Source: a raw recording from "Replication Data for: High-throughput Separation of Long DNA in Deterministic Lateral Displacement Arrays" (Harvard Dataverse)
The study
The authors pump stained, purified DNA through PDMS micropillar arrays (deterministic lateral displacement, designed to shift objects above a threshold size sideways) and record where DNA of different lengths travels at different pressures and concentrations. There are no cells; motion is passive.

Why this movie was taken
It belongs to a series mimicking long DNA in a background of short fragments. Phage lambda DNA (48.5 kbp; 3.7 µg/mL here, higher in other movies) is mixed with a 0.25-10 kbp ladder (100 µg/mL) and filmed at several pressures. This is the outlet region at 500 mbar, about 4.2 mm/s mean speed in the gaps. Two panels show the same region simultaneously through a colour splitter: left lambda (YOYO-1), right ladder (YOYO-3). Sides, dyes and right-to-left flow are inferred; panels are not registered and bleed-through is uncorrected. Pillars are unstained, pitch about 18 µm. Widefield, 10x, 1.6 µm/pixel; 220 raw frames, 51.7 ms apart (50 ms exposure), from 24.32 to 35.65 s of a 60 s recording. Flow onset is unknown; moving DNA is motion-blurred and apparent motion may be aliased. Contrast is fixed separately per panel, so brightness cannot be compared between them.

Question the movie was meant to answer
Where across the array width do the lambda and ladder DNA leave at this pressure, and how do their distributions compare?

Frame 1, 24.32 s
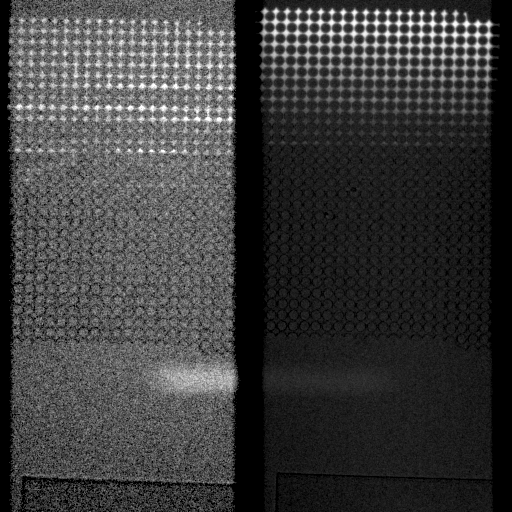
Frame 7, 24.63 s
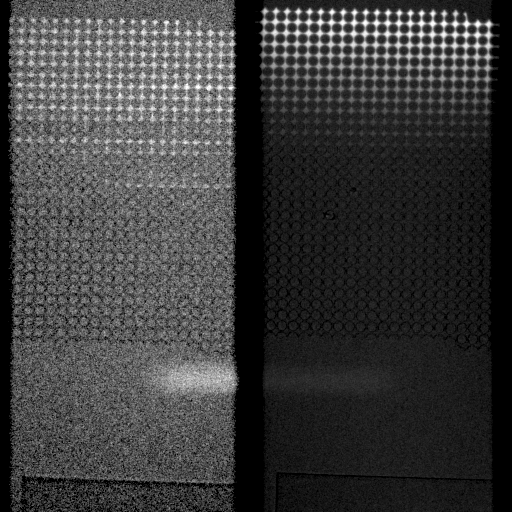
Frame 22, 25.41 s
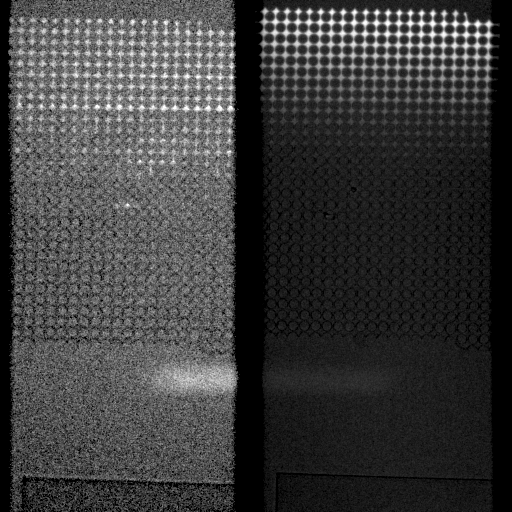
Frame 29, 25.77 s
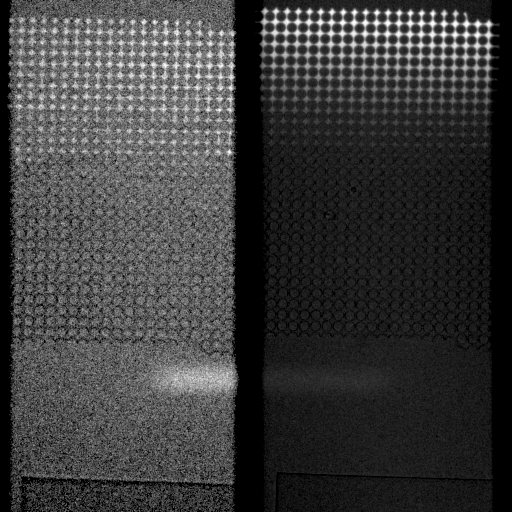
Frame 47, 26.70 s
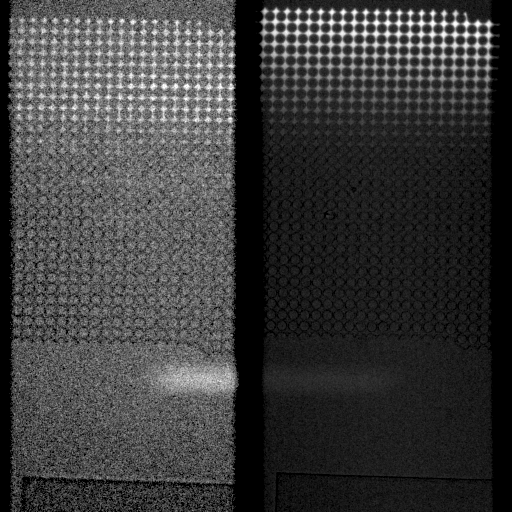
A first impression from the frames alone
Off-centre pool shape in bright lambda runs may show directly which DNA is being bumped. Seen: in many bright lambda runs (lanes nine and thirteen at 24.32 s, lane ten at 26.23, 27.22 and 28.87 s, and the lane-nineteen object at 28.87 s) the lit pools look like domes. They bulge toward the ladder-rich edge and join along a straighter inner base. Fainter lambda pools and ladder pools look more like symmetric stars. Inference: DNA in the outer half of each gap follows streamlines that bulge outward in every pool. A bumped coil should also sit there, against the pillar row that stops it stepping outward. If so, position within the lane separates bumped from zigzagging DNA without a longer field, which the notes say lane-keeping over twenty pitches cannot do. Pools are only about ten pixels across, so aberration or saturation could fake the shape.

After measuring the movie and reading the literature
Bright DNA runs ride one side of lanes
In one recording of a pillar-array DNA sorter, most bright pulses of long DNA travel along one side of their lane while dimmer DNA fills the lane more evenly; whether the pillars are holding that DNA back is untested, and the pattern does not follow sorting performance in the other recordings.

What is missing first: no bead or known bumped/zigzag reference exists here, the ladder control is inconclusive, and the pressure test came out against the idea. So whether pool shape shows bumped DNA cannot be told.

The shape itself is real in the main movie. Long DNA runs in lanes between pillar rows, and each lane widens into pools. I fitted the lattice, undid the display gamma and measured ladder-side against inner-side light, judging brightness from neighbouring pools. In single frames 158 of 191 very bright windows lean to the ladder side, 30 are symmetric and 3 inverted; among 672 mid-bright windows 391 lean, 173 are symmetric and 108 inverted. Bright DNA is significantly more domed than faint DNA in 7 of 9 usable lanes; lanes 4 and 6 are exceptions. The one far object leans in all five frames measured. Averaging did not create this, since it is visible in single frames, and the same pixels give both shapes; 0.1% are saturated. The 50 ms exposure blurs each run along the lane, and 11 s of one recording were examined.

The contrast is not general: 4 of 7 lanes at 2000 mbar, 1 of 10 at 200 mbar, and in concentrated samples 1 of 25 (8 reversed) and 2 of 18. It is weak where the paper separates lambda well and present where it reports no displacement, the opposite of a bump label.

Some evidence still fits bumping. The lattice shear means flow leaks to the ladder side relative to the lanes (inferred). Inner-half signal drifts outward over twelve pitches (share 0.42) without returning (0.01), and only 0.16 [0.12, 0.19] of outer-half signal enters the next lane, against 0.40-0.57 in rough passive simulations. But the simulation misses inner-half retention, ladder DNA gives 0.06 or 0.41 depending on detrending, and near-ladder lambda crosses no more than the rest. Ladder fluctuations, domed too, largely follow lambda.

I put outer-half streaming at 92%, bumping as its main cause at 40%, passive plumes at 35%, elastic migration at 20%, and shape as a reliable label at 7%. The paper does not analyse in-lane position in the text read. The nearest opened result is beads shifted between streamlines by pillar repulsion (PMC5871788); asymmetric pools in concentrated DNA are in PMC10603618. What is left as new is a measured offset without an established cause.

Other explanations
1) Passive outer-half plume (inlet history or stream-edge gradient, no bumping): about 35%. For: any solute on those streamlines looks the same; domes at 2000 mbar in lanes 6-7, at the stream edge, where dilute lambda is not displaced; ladder low crossing share without detrending. Against: interior lanes in the main movie; only 3 of 191 very bright windows inverted; lambda crossing share below the rough passive simulation.
2) Elastic migration, dead zones or vortices: about 20%. For: the contrast is stronger at 500 and 2000 mbar than at 200 mbar; such structures are published for concentrated lambda; ring-like pools at 230 ug/mL. Against: C/C* about 0.07, and the bias has one sign.
3) Aberration, saturation, display or averaging: under 3%. Same pixels give both shapes; seen in single frames; 0.1% saturated.
4) Brightness marks narrow streams and not bumping: not excluded and can coexist with any of these; in the concentrated 500 mbar movie lanes 21-25 are domed when faint too (0.19-0.58), so lane position matters rather than brightness.
5) Aggregates bumped harder: possible for the one far object; not testable here.

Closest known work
Nearest opened: PMC5871788 (passages opened): 1 um beads in DLD; electrostatic repulsion from the pillar shifts beads to another streamline and changes their motion. Same principle (distance from the pillar sets the mode); differs: beads, no DNA, no pool-shape readout.
PMC10603618 (passages opened): concentrated lambda DNA with dead zones and asymmetric vortices inside pools; differs: viscoelastic, shaped pillars, not offered as a bump signature.
PMC9611613 (source, main text opened): same data, stream-level only.
PMC10893274 (passages opened): vortex pairs and streaks in DNA flow; differs similarly.
PMC5827740 (opened by keyword, no match): abstract only used; viscoelastic shift of critical size.
PMC6630740, PMC12113680: search results only.
That bumped objects ride about a radius from the pillar is textbook (established knowledge). Left as new: only the measured in-lane offset of DNA runs in widefield movies, without an established cause.

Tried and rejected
- Bright-over-faint contrast as a general rule: fails at 200 mbar (1 of 10 lanes) and in concentrated samples (1 of 25 with 8 reversed; 2 of 18).
- Whole-lane runs becoming more domed downstream (passive prediction): not seen, 0.32-0.41.
- Ladder panel as passive control: contaminated by lambda, result depends on detrending.
- Near-ladder lambda lanes 2-4 as positive control: 0.17 [0.05, 0.29] vs 0.16; detrended, too noisy (0.41 [-0.49, 0.51]). An earlier 0.36 without error bar dropped.
- Neck centroid as second measure: too noisy.
- Crossing share by pressure: 0.09 [-0.01, 0.19] at 200 mbar overlaps 0.16 at 500 mbar; no trend.
- High-concentration transfer analysis: inner-to-outer share only 0.22 over 12 pitches at 500 mbar, unlike 0.42 in the main movie.

